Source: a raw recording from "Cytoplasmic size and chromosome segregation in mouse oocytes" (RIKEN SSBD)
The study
The authors halve or double the cytoplasm of mouse oocytes, film them alongside controls, and ask whether cytoplasmic size affects the acentrosomal spindle and chromosome segregation in meiosis I.

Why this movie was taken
It is one of many live recordings made to compare oocytes of different cytoplasmic size; the file name links it to Figure 1C. Whether this oocyte is halved, doubled or a control was not recorded, nor was its stage at the first frame. Left panel: confocal fluorescence, a maximum projection of 11 planes 4 µm apart, so depth is lost. Green (EGFP channel) is probably spindle microtubules and magenta (mCherry channel) probably chromosomes; both are inferred, as the archive names no markers. Right panel: transmitted light, middle plane only. 0.119 µm per pixel, field 53 µm. 199 frames, about 5.04 min apart, 0 to 998.3 min; 29 are missing and black. Whole-field jumps are probably the microscope re-centring on the chromosomes. Images are smoothed, gamma 0.8, with fixed contrast per channel, so a weak channel can show mostly background; bleaching is uncorrected. The recording was not selected for its content and may be uneventful.

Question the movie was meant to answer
How do the green and magenta signals change in amount, shape, arrangement and position over the recording, and does the cell change in transmitted light?

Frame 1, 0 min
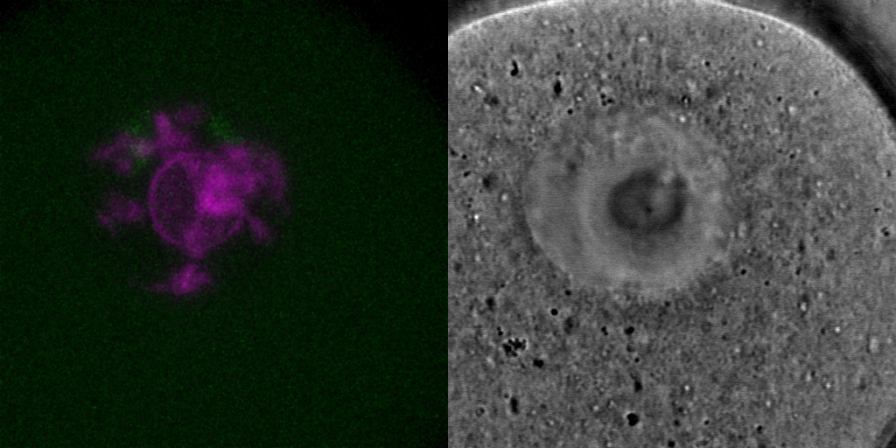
This is a fully grown mouse oocyte, probably still in prophase I arrest or just leaving it. Transmitted light shows a large germinal vesicle, about 24 µm across, with a dense nucleolus and granule-free nucleoplasm set within granular cytoplasm. The envelope is smooth on one side and less distinct on the other, which may reflect the focal plane or approaching breakdown.

The chromosome marker outlines the nucleolus as a thin chromatin rim, brightest in a mass on one side, with separate clumps farther out in the nucleus. In other work, a chromatin rim around the nucleolus typifies grown oocytes that are competent to mature. The clumps are probably bivalents, not yet gathered on a spindle. The microtubule marker is mostly diffuse, apart from faint patches near the nuclear edge that may be microtubule-organizing centres (MTOCs).

Normally, Cdk1 activation dissolves the envelope. Mouse oocytes lack centrosomes with centrioles, so many MTOCs and chromatin-driven nucleation build a microtubule ball that slowly becomes bipolar. Bivalents align, the spindle moves to the cortex, and anaphase sends half the chromosomes into a small polar body. The experiment asks whether the amount of cytoplasm, which supplies and dilutes spindle and checkpoint factors, alters this. The visible arc of cortex does not reveal this oocyte's size class.

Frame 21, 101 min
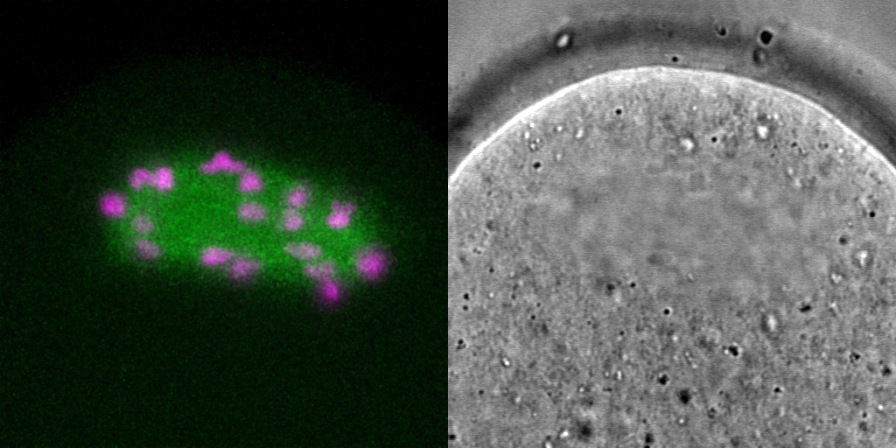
The oocyte has resumed meiosis and is now in prometaphase I. Its nuclear envelope and nucleolus were still present at 5 min and gone by 10 min, so the first frame caught it minutes before breakdown, probably as Cdk1 became active. The chromosomes lost their rim around the nucleolus, condensed and by 25-30 min had drawn together into a knobbly cluster, with only faint microtubule patches beside it, possibly MTOCs.

Bipolar spindle assembly followed quickly. By 40 min microtubules filled a mass about 18 by 13 µm among the chromosomes, probably by MTOC and chromatin-driven nucleation. It stretched to about 27 µm by 55 min and 32 µm by 81 min while its width hardly changed, as expected if Kif11 slides antiparallel microtubules apart, its role in other mouse oocytes (PMC12457643). The spindle excludes granules, which explains the smooth zone in transmitted light. The clustered chromosomes spread with it and separated into compact bodies, probably bivalents, lying mostly at its edges and out to both ends. In other work, bivalents are carried to the spindle surface before they gather at the equator.

Between 86 and 101 min they shift position but form no plate, so stable bipolar attachment is probably incomplete. The blunt ends suggest that the poles are not yet focused. Scattered chromosomes here are not evidence of anaphase.

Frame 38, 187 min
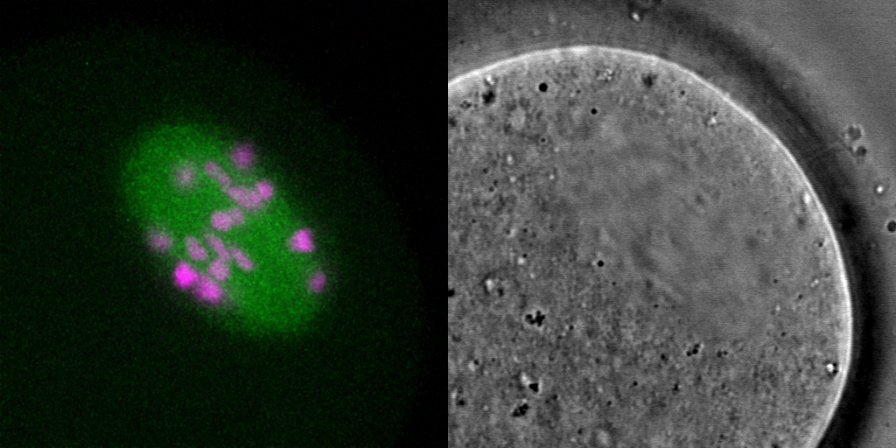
The oocyte is congressing its bivalents during prometaphase I. Through 156 min a group still sits at one blunt spindle end while others move toward the middle; by 171 min that group has begun to disperse, and at 187 min the end is nearly clear. Most bivalents now form a loose, slanted band across the spindle, with two stragglers toward the other end. Several look stretched along the spindle axis, as expected if kinetochores are starting to pull homologues toward opposite poles, though attachments cannot be seen.

The spindle has widened by roughly a fifth, to about 17 µm, and shortened by about a tenth, to about 28 µm, with rounded, unfocused ends. Microtubules are probably still being reorganized by motors and merging MTOCs as chromosomes slide and are pushed inward. Projection may exaggerate the width.

The spindle lies roughly along the nearest cortex in both frames, so its apparent turn is probably partly rotation of the whole oocyte. There is no clear migration toward the cortex, and no anaphase or polar body yet.

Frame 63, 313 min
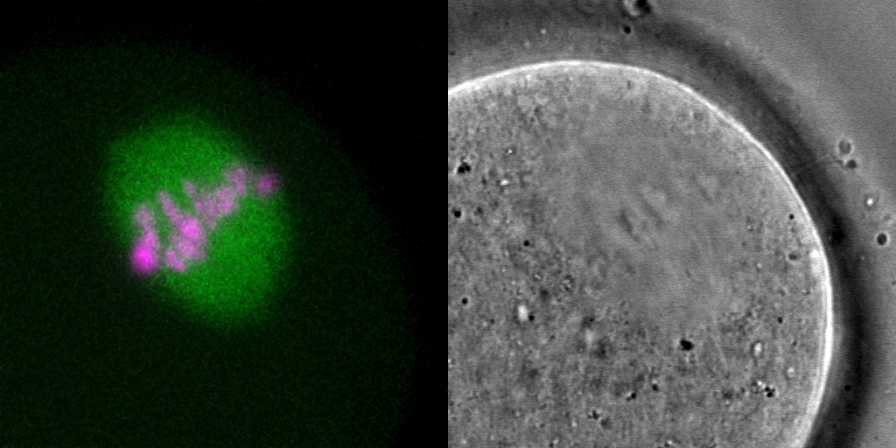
The oocyte is now in late prometaphase I, approaching metaphase I, with its bivalents gathered at the spindle equator. By 202-227 min most had left both ends and formed a band across the middle, but the band did not tighten steadily: one or two bivalents lay off it toward one end around 252 min, and at 292-297 min several strayed to either side. By 313 min those stragglers have joined a loose, uneven band, with some bivalents at the spindle's margins. Such excursions fit repeated loss and correction of kinetochore attachments.

Many bivalents now lie stretched along the spindle axis, also visible as parallel streaks in transmitted light. This supports homologues being pulled toward opposite poles, though the attachments themselves remain unseen.

The spindle remains a broad barrel with blunt ends. It has shortened from about 28 to 24-25 µm, mostly by 250 min and alongside congression, while staying about 18 µm wide. It also appears to have edged toward the cortex: its centre lies about 14 µm from the nearest cortex, against 17 µm before, side-on rather than pole-first. A changing focal plane could contribute. There is no anaphase, and the spindle checkpoint is probably still delaying it.

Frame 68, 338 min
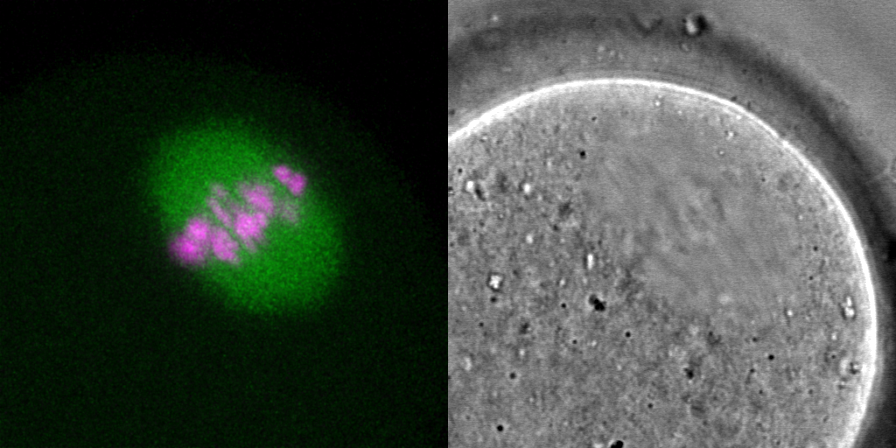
The oocyte is still holding in late prometaphase to early metaphase I, with its bivalents oscillating around the spindle equator. At 318 and 323 min one bivalent sits off the band toward one pole and another lies slightly toward the opposite pole. By 328-333 min both have merged with the group, so corrections now seem to take minutes and cover only a few micrometres. This suggests that most bivalents are under opposing pulls and that only a few attachments are being adjusted, although kinetochores are not visible.

The band is a little more compact at 338 min but remains uneven: bivalents crowd one spindle margin, while a two-lobed one sits apart at the margin facing the cortex. The lobes may be homologues under tension, not separating.

The broad, blunt-ended spindle keeps its size and still lies roughly parallel to the nearest cortex, with no clear approach to it. Without any anaphase or cortical bulge, the checkpoint is probably still active, or APC/C activity is not yet sufficient.

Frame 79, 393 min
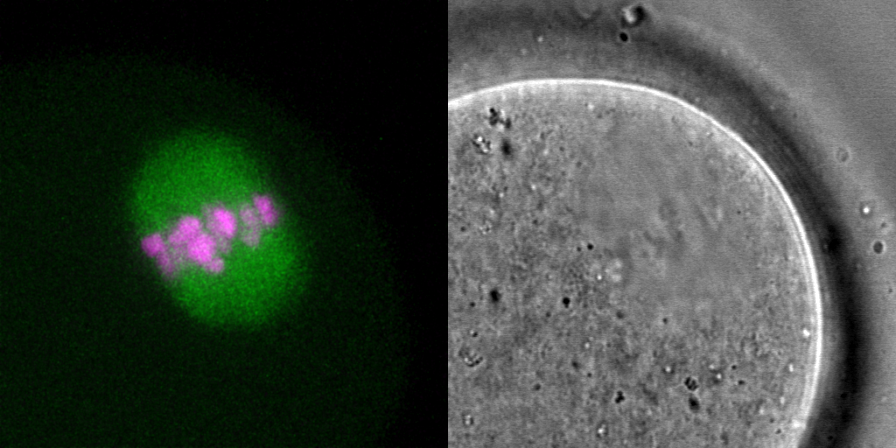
The oocyte is still holding in late prometaphase to early metaphase I, its bivalents repeatedly loosening and regrouping at the equator. At 363 min they open into an uneven oval, almost two rows a few micrometres apart, but by 373 min they have rejoined into one band. That reversal argues against anaphase, in which separated homologues would keep moving poleward. Adjustments of kinetochore attachments could explain the loosening. Alternatively, the bivalents may form a belt around the broad spindle, seen more open when the spindle tilts.

The band loosens slightly again at 383 min and is tighter at 393 min, though still lumpy, with bivalents out at both spindle margins. The spindle looks a little shorter and rounder, which may be tilt in projection, and its ends remain blunt.

It has come no clearly nearer the cortex, which remains smooth without a polar-body bulge. Sustained alignment without segregation fits continued checkpoint restraint of APC/C, or simply slow maturation toward its activation; the markers cannot distinguish these.

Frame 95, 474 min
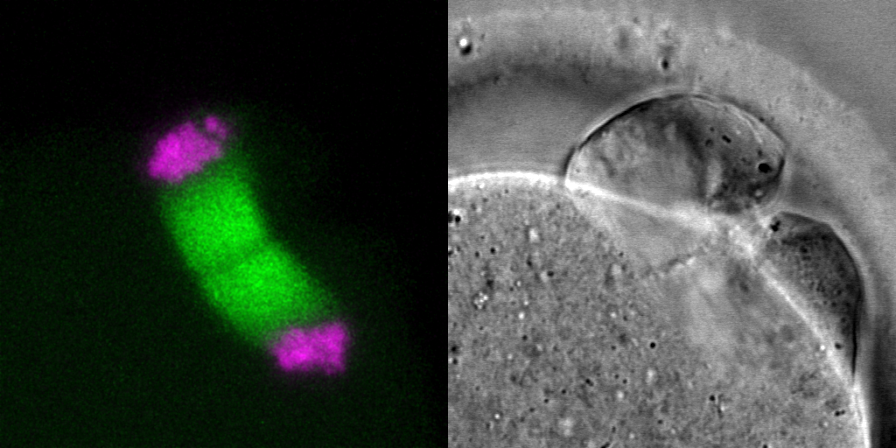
The oocyte has completed chromosome separation and is now in late anaphase I to telophase I, with polar-body formation under way. Its bivalent band loosened once more at 439-444 min, closed to its tightest at 449-454 min, then opened at 459 min into an oval of smaller bodies. That last opening was probably anaphase onset, because by 464 min two sets lay 19-20 µm apart. They reach about 25 µm at 469 and 28 µm at 474 min, so most of the separation took only minutes. This fits APC/C activating separase, which cuts arm cohesin and releases homologues. No lagging chromosome is visible between them.

The barrel has lengthened into a narrow, bent central spindle. The microtubule marker dips at its middle, probably where dense antiparallel overlaps exclude it.

The spindle had edged to within 1-3 µm of the cortex, still parallel to it. By 464 min, within about 5 min of separation, the cortex had already risen over both sets with a deep cleft opposite the midzone. Both masses probably signalled to it through Ran-GTP. In other mouse oocytes, most first spindles enter anaphase perpendicular to the cortex, and furrowing comes about 10 min earlier when they do not (PMC6168559). Cytokinesis looks unfinished, and which mass will be expelled remains uncertain, although one already appears within the larger protrusion.

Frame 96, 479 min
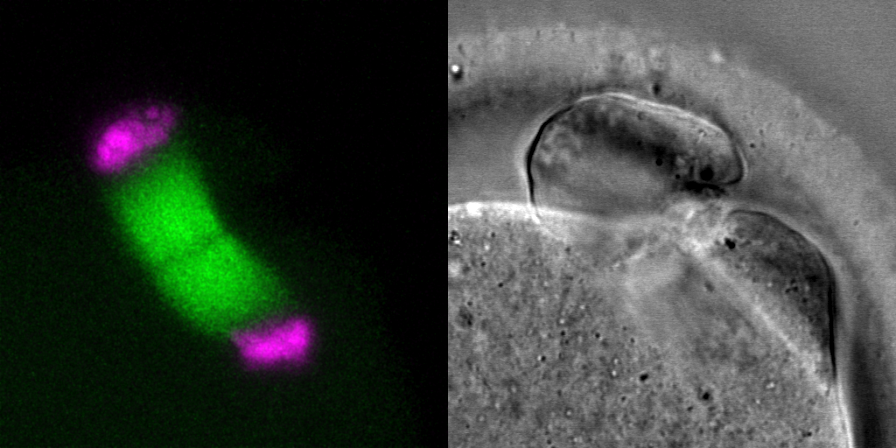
The oocyte is finishing anaphase I and moving into telophase. Its two chromosome sets move only about 2 µm farther apart, to roughly 30 µm, compared with the rapid separation by 474 min. Most poleward movement is therefore over, and sliding of antiparallel midzone microtubules probably drives what remains. Both sets look denser, and the small bodies at the outer edge of one have largely merged into it, with no chromosome left behind.

The central spindle remains wide and bent, with its midline dip fainter but still present, so it has not yet been pinched into a midbody. The cleft between the protrusions lies against its concave side at the midzone, where centralspindlin and RhoA probably guide the furrow, so ingression may be one-sided.

One set sits inside the larger protrusion, which has become more rounded, while the other lies in granular cytoplasm beneath the smaller one. The larger protrusion is thus the likelier polar body; the smaller may later retract. Cytokinesis is not complete.

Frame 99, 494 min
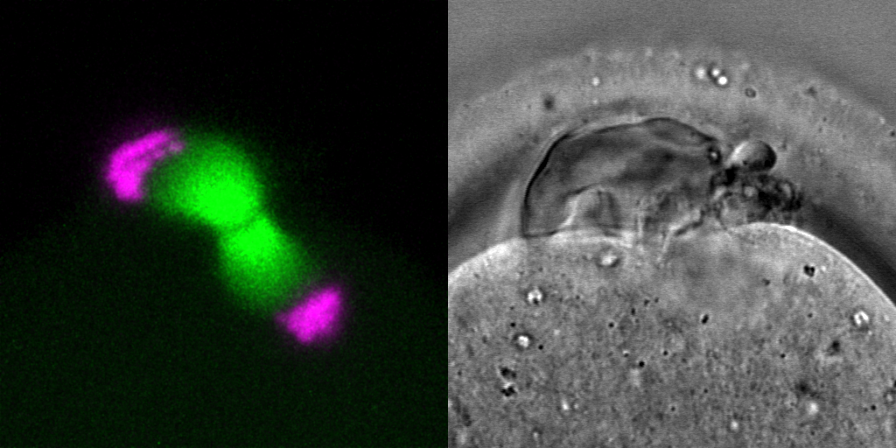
The oocyte is pinching its central spindle as the first polar body forms, and the competition between its two protrusions is settled. The smaller protrusion had flattened by 484 min, restoring a smooth cortex over the retained chromosomes, while the larger one persists with the other set inside it. This supports the earlier prediction. In fertilized mouse eggs in meiosis II, the protrusion over the retained set likewise collapses as that set moves away and less Ran-GTP reaches the cortex, which recruits myosin II (PMC8448345); the same may apply here.

The midzone narrows modestly by 484 min and sharply by 494 min, to roughly 6-7 µm, giving an hourglass whose waist lies at the base of the polar body. The microtubule marker becomes denser on both sides of the persistent midline gap while its total hardly changes, as expected if an actomyosin ring is squeezing existing antiparallel bundles together toward a midbody. Microtubules still cross, so abscission has not occurred.

The chromosome sets reach their greatest separation, about 31 µm, at 484 min and lie about 28 µm apart at 494 min, perhaps because the spindle bends or tilts as it is pinched. The outer one curves into a crescent. The polar body is now wrinkled, with small blebs beside it, perhaps from strong cortical contractility or early fragmentation.

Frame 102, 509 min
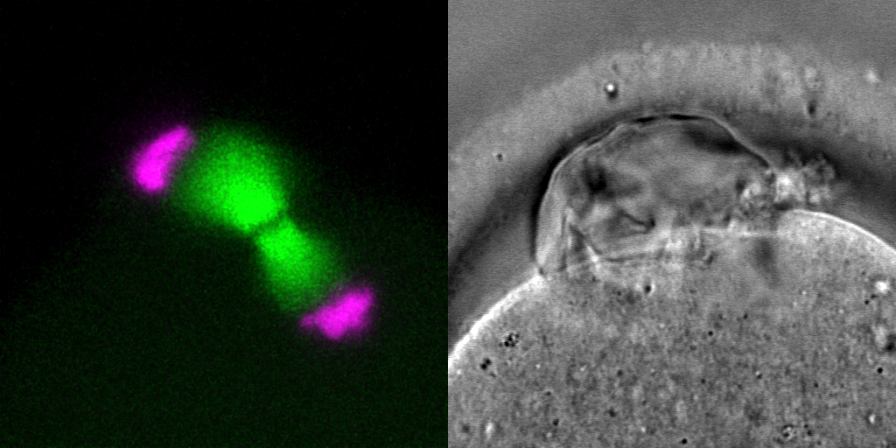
The oocyte is slowly tightening the connection to its first polar body, and furrowing has slowed. The waist of the central spindle narrows from about 6.5 to 5 µm in 15 min, while the midline gap becomes a little more distinct and dense microtubules remain on both sides. This fits a maturing midbody, with packed antiparallel overlaps and their crosslinkers probably keeping the marker out of the gap; a gap alone does not mean that the bridge has been cut.

The microtubule half inside the oocyte narrows, while the polar-body half stays broad and diffuse away from the waist. The chromosome sets remain about 28 µm apart, so spindle elongation has stopped. The outer crescent shortens and its strands merge into a denser bar, suggesting chromosome clustering, although rotation could contribute.

The polar body stays wrinkled, with a more continuous boundary at its base. The rounded bleb beside it is gone by 504 min, through retraction, collapse or movement out of the single plane.

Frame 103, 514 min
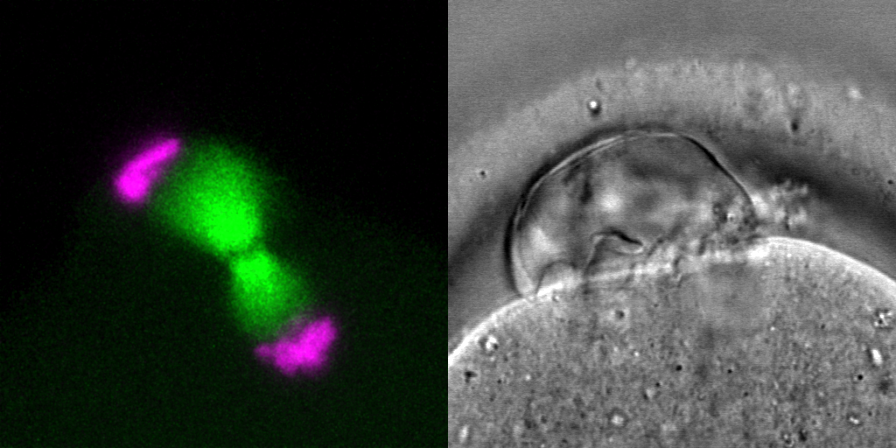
The oocyte is swinging its late-anaphase I spindle more upright against the cortex while the polar-body bridge stays intact. The waist stays near the base of the polar body, so the spindle seems to pivot about it: the axis tilts by about 10° relative to that base, and the retained chromosomes swing toward the polar-body side and slightly deeper. In other mouse oocytes, spindles that begin anaphase parallel to the cortex rotate as the furrow ingresses on one side; unequal cortical forces could do the same here.

The chromosome sets stay about 28 µm apart, and the waist does not measurably narrow. On the oocyte side, microtubules become denser beside the midline gap, consistent with continued midbody maturation before abscission.

The polar body rounds up and its outer edge smooths, perhaps as cortical tension evens out, though folds remain near its base. Its chromosome bar lengthens and thins again, so the earlier shortening was probably partly rotation rather than lasting clustering.

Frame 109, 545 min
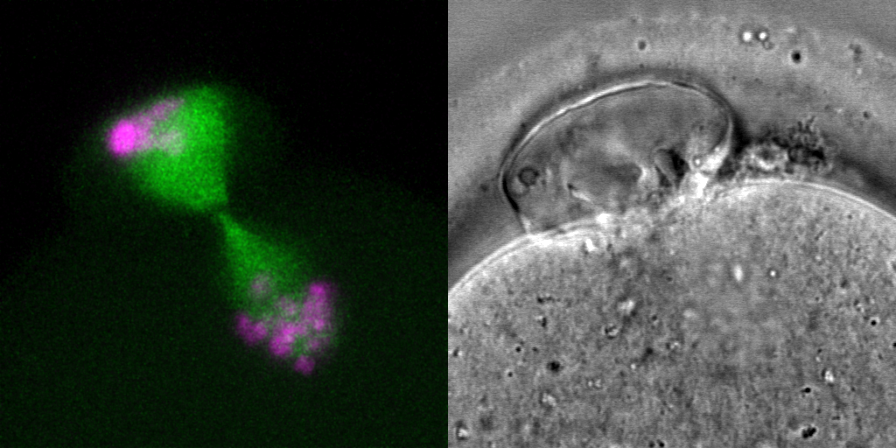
The oocyte is closing the polar-body bridge and apparently leaving telophase I for prometaphase II. The waist changes little through 519 min, then narrows from about 3-4 µm at 529 min to 1-2 µm at 545 min. The oocyte-side microtubules taper to a point at the persistent midline gap, as expected for a compacted midbody, but abscission cannot be judged.

The microtubule marker dims around the waist, probably as midzone bundles disassemble; bleaching alone would hardly act so quickly and locally. Meanwhile, the retained chromosome mass loosens from 529 min and breaks into separate small bodies, probably dyads, with microtubules reaching among them. No nucleus forms. In other mouse oocytes, Cdk1 activity rises again without S phase and a second spindle assembles, which fits this dispersal.

The polar-body chromosomes behave differently: one dense knot remains at the end of a fainter spread, perhaps through uneven clumping or overlap in projection.

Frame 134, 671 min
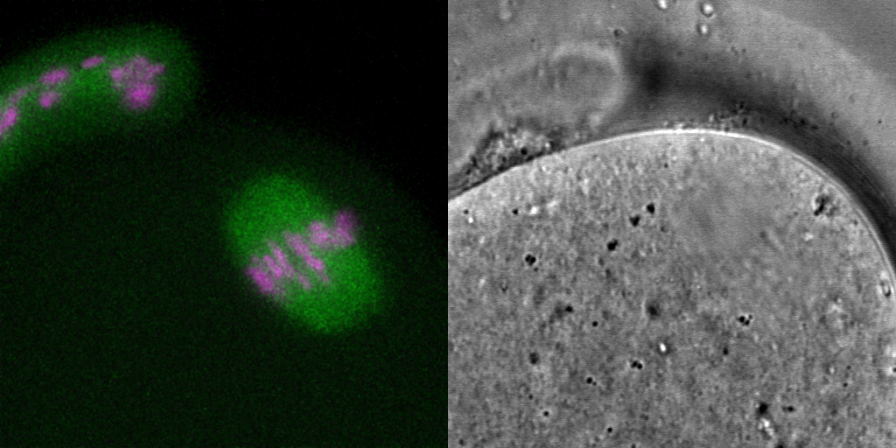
The oocyte has entered meiosis II and is probably now at or near metaphase II, confirming the earlier reading of a direct move into a second division. The last thread of midzone microtubules thinned from 550 min and is gone by 570 min, so abscission is likely. Meanwhile microtubules spread among the retained, dispersed chromosomes and by 560-570 min formed a new barrel-shaped spindle, settling at 20-21 µm long against about 32 µm when the first was fully elongated. Most chromosomes moved inward, but one sat at each pole from 570 to 590 min. The outer one had left by 600 min and the one at the pole nearer the polar body by 630 min, probably by congressing.

The chromosomes now form a ragged equatorial band, many elongated along the spindle axis, as expected for dyads whose sister kinetochores are pulled oppositely. The spindle lies near the cortex and roughly parallel to it. Mouse eggs normally arrest here because Emi2 restrains APC/C, though arrest is not yet shown.

The polar body has lengthened along the oocyte and lost its organized microtubules, leaving diffuse marker. Its dense chromosome knot has loosened into two clumps with smaller bodies between, without a second aligned plate.

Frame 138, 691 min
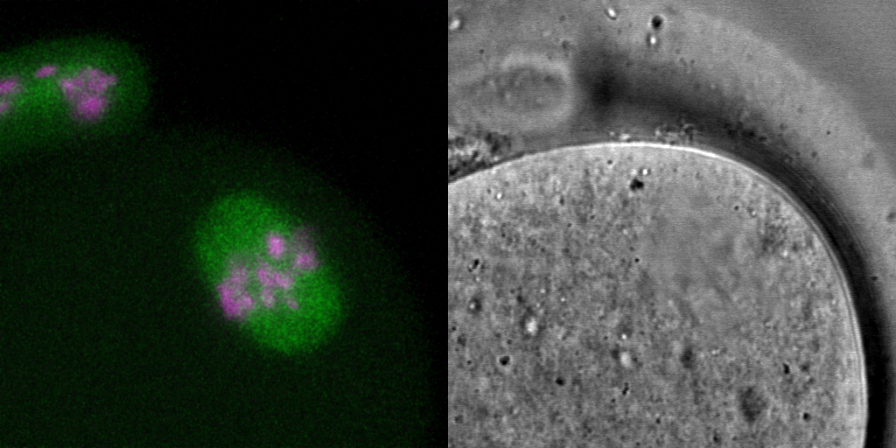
The oocyte probably remains in metaphase II, its dyads still held around the equator of an intact spindle. At 686 min they form a clear row of separate bodies, most stretched along the spindle axis, which supports sister kinetochores being pulled toward opposite poles. By 691 min, only 5 min later, that row has opened into a broader oval of rounder bodies.

Spindle tilt is the likeliest explanation: a belt of chromosomes seen edge-on looks like a row, but seen obliquely it opens up, and stretched dyads look shorter. The spindle axis swings by roughly 10-15° and back over these frames, so it is not rigidly anchored. Real loosening of alignment is also possible, as is the start of anaphase II, since similar opening preceded anaphase I. Against anaphase, the spindle stays about 21 µm long and no two poleward groups are visible.

The polar-body chromosomes stay scattered without a spindle. The cortex over the oocyte's spindle remains smooth, with no second polar-body bulge.

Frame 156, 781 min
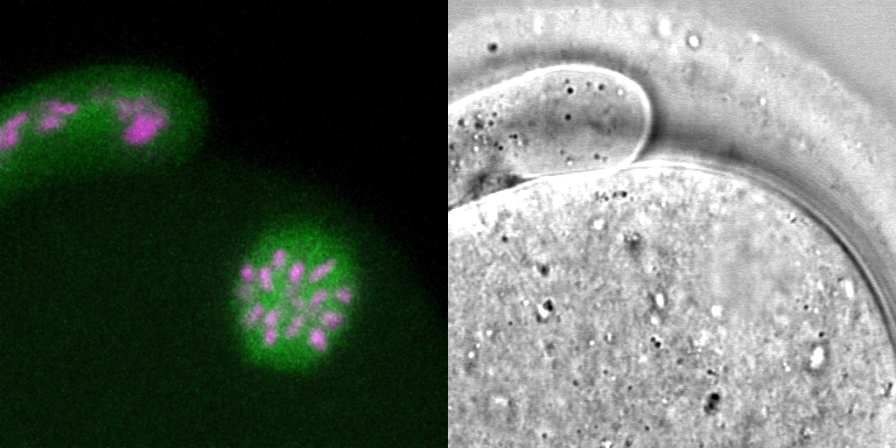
The oocyte is probably holding in metaphase II. Over 90 minutes its dyads stay within one intact spindle and never form two separating groups. Anaphase I took at most about 15 minutes to separate the chromosomes, so the opening at 691 min was not the start of anaphase II. This persistence fits arrest with Emi2 restraining APC/C, though APC/C activity is not visible.

The spindle is turning within the oocyte: its projected axis swings by roughly 40-45° relative to the polar body, so it no longer lies along the nearest cortex. The dyads alternate between a ragged band and an open oval, and by 781 min they spread into a rosette of about 15-20 separate, mostly elongated bodies. The spindle outline shortens and rounds at the same time, to roughly 18 by 15 µm. Both changes are expected if the spindle also tilts toward the viewing axis, exposing the chromosome belt more face-on; true shortening cannot be excluded. It stays close beneath the curved cortex while it turns.

The polar body still holds irregular chromosome clumps in diffuse microtubule marker, with no organized spindle. The oocyte's cortex remains smooth, without a second polar-body bulge.

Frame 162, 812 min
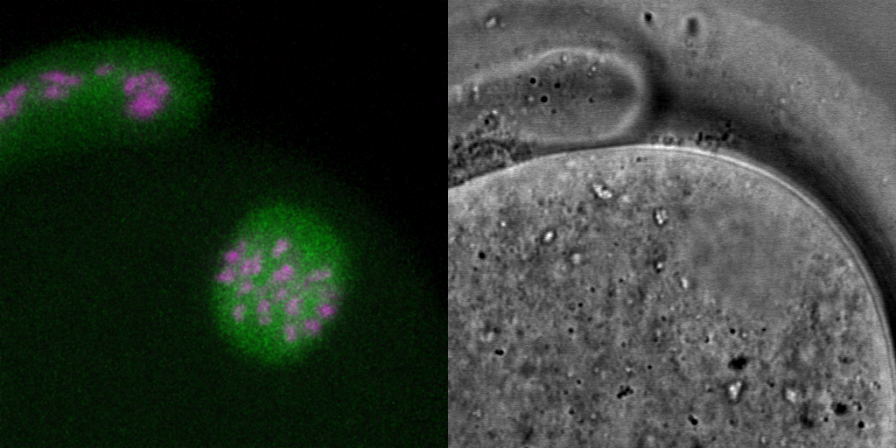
The oocyte is still holding in what is probably metaphase II, with its dyads almost fixed relative to one another. From 787 to 797 min the same constellation of about 15-20 bodies can be recognised. By 812 min it has become a slanted oval of more similarly oriented bodies, without two groups pulling apart, while the spindle's projected axis turns about 20° farther in the same direction as before. Such coordinated change fits a whole chromosome belt turning and tilting with its spindle better than individual dyads losing attachment, although projection hides their depth.

The spindle is now roughly 19-20 by 16 µm, not progressively shrinking, which weakens true shortening as the reason for its rounder outline. It still excludes granules and lies just beneath a smooth cortex, without a second polar-body bulge. Another half hour without segregation further supports arrest.

In the polar body, the dense knot resolves into several lobes, perhaps through rotation, and still has no organised spindle. Its softer edge probably reflects a focal shift rather than membrane breakdown.

